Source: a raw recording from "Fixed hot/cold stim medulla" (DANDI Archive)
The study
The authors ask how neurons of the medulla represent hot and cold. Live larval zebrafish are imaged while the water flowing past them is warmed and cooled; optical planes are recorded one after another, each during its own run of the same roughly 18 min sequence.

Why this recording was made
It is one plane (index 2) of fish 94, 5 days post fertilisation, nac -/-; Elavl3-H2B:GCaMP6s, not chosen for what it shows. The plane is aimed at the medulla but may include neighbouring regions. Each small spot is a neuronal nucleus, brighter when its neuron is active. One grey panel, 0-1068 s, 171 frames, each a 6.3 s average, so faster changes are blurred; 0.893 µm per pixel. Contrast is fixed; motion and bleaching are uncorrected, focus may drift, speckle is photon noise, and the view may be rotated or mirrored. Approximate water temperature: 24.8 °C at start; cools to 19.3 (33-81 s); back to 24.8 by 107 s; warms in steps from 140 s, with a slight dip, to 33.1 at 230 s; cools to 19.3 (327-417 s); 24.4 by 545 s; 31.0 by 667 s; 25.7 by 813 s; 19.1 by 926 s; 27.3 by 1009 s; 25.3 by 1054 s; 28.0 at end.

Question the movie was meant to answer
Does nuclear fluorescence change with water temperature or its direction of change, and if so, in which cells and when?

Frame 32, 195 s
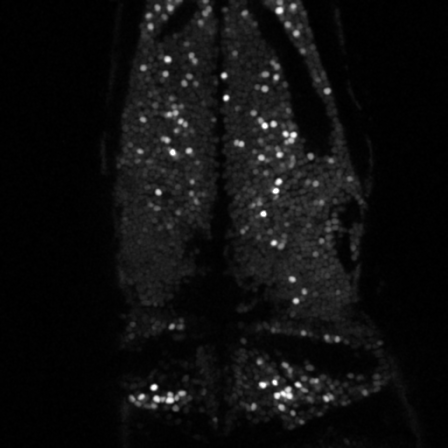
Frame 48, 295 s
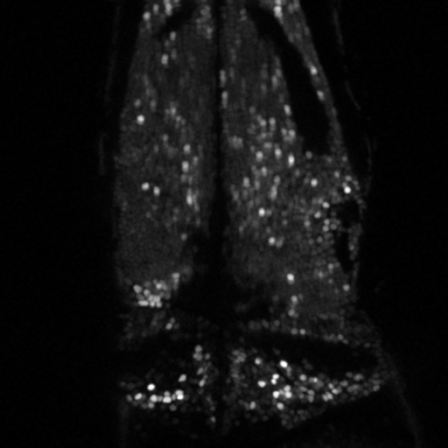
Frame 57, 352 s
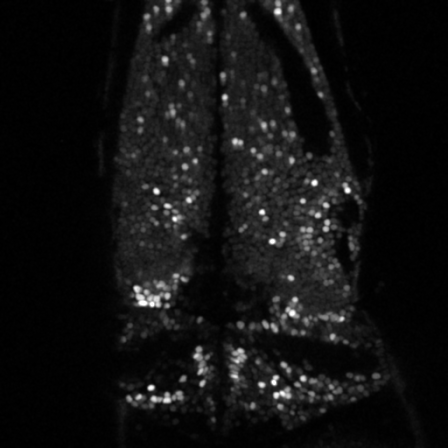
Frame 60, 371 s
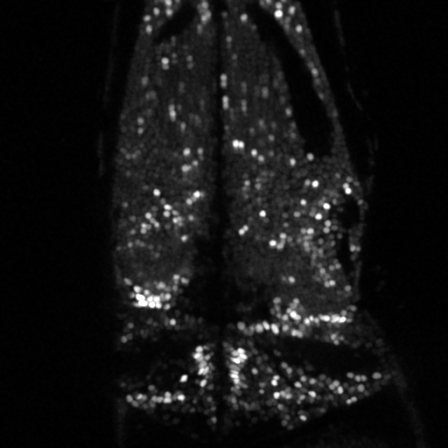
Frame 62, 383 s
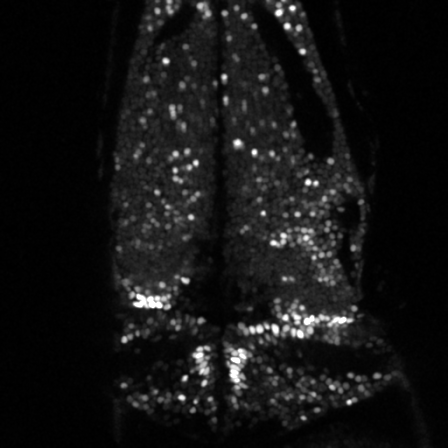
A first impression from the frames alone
A compact group switches on while the water is still near 32 °C, as heating ends. Seen: the group is dark at 195-214 s, faint at 239 s, bright by 270 s and sustained to 333 s, before the steep cooling. Dozens of neighbouring nuclei rise together. The same group later fires strongly in cold water. Inference: a cooling-associated population activated in hot, almost steady water suggests a signal for the end of warming, for very slow cooling, or for prolonged heat, not a cold sensor. Plane movement at 233-257 s weakens the onset time.

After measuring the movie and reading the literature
One cold-responding cluster also lights near peak heat
In one larval zebrafish, a tight cluster of neurons that fires strongly in cold water also switches on, cell by cell, just as the water reaches its hottest point (about 33 °C), in two neighbouring planes recorded in separate runs; a second fish shows a burst at its heat peak, but not preferentially in its cold-responding cells.

The cluster is real. In fish 94, plane 2, a compact group at the broad end of the hindbrain field stays dark through the first heating steps, then brightens more than fourfold between 232 and 276 s, remains bright, and becomes brighter still in the steep cooling. Thirteen of 18 segmented nuclei join in, against 0 to 4 of 18 in clean control windows. They are visible, dim, before they light, and come on one after another over about 40 s. Drift is under a pixel and the largest movement leaves them dark. A small focus change before onset cannot be fully excluded.

Could the processing have made this? Averaging to 6.3 s blurs onset by about a frame and hides faster events, the fixed contrast clips the brightest nuclei in the cold phase (so the cold response is underestimated), and one plane cannot show cells above or below. None of these creates staggered onsets in nuclei already in view.

The timing needs correcting. First cells start at 226-232 s, at 32.6-33.1 °C: the top of the ramp, not a settled 32 °C plateau.

It repeats in the adjacent plane of the same fish, in a separate run (5 of 7 nuclei), though only briefly. That is one fish. Fish 88 has a bilateral burst at its 34 °C peak, starting while water still warms, but its burst cells are cold-active below the local base rate. Fish 62, heated to 31 °C, shows no specific event; that is a weak negative.

Several measurements went against a broad reading. Nowhere do heat-peak cells overlap cold cells more than chance. Across all segmented cells the peak is only modestly special. The two runs of fish 94 differ in duration. And the weaker 31 °C hold, which evokes little, always comes second, so heat level and order cannot be separated.

The cause is untested. End of warming and slow cooling as such are disfavoured, because similar turns at lower temperature give little. Cold and cooling models predict nothing here; adding accumulated heat raises explained variance from 0.61 to 0.87 and 0.69 to 0.77, but heat gated by cooling does equally well. Strong heat is the likeliest driver; a heat-sensitised cooling response, or struggling, remains open. 'Not a pure cold sensor' is supported for this cluster in this fish only.

The record holds no results. The nearest paper opened concerns mouse spinal neurons with heating and cooling responses; the zebrafish cooling surge bears only on the cold phase. What remains new is a modest case: one cluster, one fish. The decisive test is randomised holds at 31-34 °C with tail recording and a reference marker.

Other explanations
(a) COOLING RESPONSE SENSITISED BY PRIOR STRONG HEAT (about 25%). For: most main-movie recruitment occurs while water falls 33.1 to 32.2 °C; re-rise in slow drift in the adjacent plane; vigorous rise when the 31 °C hold cools (105 at 773 s, 158 at 811 s); equal or slightly better model fit. Against: first cells start at or before the peak.
(b) STRUGGLE, AROUSAL OR SPONTANEOUS NETWORK STATE (about 15%). For: a 1.0 px jump at 232 s just precedes the adjacent-plane burst; neighbour-to-neighbour spread; run-to-run difference. Against: other motion events give no comparable burst. No tail recording.
(c) END OF WARMING AS SUCH (about 4%). Against: stops at 169 s and 667 s give little.
(d) VERY SLOW COOLING AS SUCH (about 3%). Against: 29.9 to 28.7 °C and 25.7 to 24.2 °C give silence or decline.
(e) FOCUS SHIFT, SPLICE, OR DIRECT TEMPERATURE EFFECT ON GCaMP (about 3%). Against: staggered single-nucleus onsets in nuclei already in plane; neighbours little changed. For: pattern correlation drop at 214 s.

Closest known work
Nearest opened: PMC8374708 (keyword passages only), mouse lamina I projection neurons with thermal ramps. Same: one population examined for heating and cooling; cooling responses adapt; heating responses depend on adaptation temperature. Differs: mouse spinal cord, fast ramps. What is left as new: a compact cluster in the zebrafish hindbrain field, lit near 33 °C and again in cooling, in one fish.
PMC8996001 (opened, passages): gradual cooling induces a calcium surge in larval zebrafish pretectum and hindbrain. Bears on the cold phase; no heat.
PMC11332243 (opened, no keyword match; abstract): human paradoxical heat sensation on cooling, dependent on warming-cooling contrast.
PMC13121368 (opened): cites preoptic temperature work only.
From memory, not tested: hindbrain heat ON/OFF and rate cells in the Haesemeyer studies; not found by my searches.

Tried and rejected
Motion or splice as cause: disfavoured. Pure cold, cooling and cold-plus-cooling models: predict no rise at 232-270 s. Cooling gate on heat dose: no clear gain over dose alone. Preferential overlap of heat-peak and cold cells: not above chance anywhere, below base rate in fish 88; my earlier use of 21 of 26 and 54 of 72 as support is withdrawn. Region-wide peak specificity: at the scale of all segmented cells the peak event is only modestly above other windows (main 27 of 76 against 14-17; adjacent plane 71 of 159 against 27-45; fish 88 44 of 122 against 18-30), so the claim is confined to the left group. An earlier count with a distant baseline gave up to 39 of 122 in the fish 88 31-32 °C hold against 43 at peak. First registration script failed, redone. Anatomical name of the group not fixed.

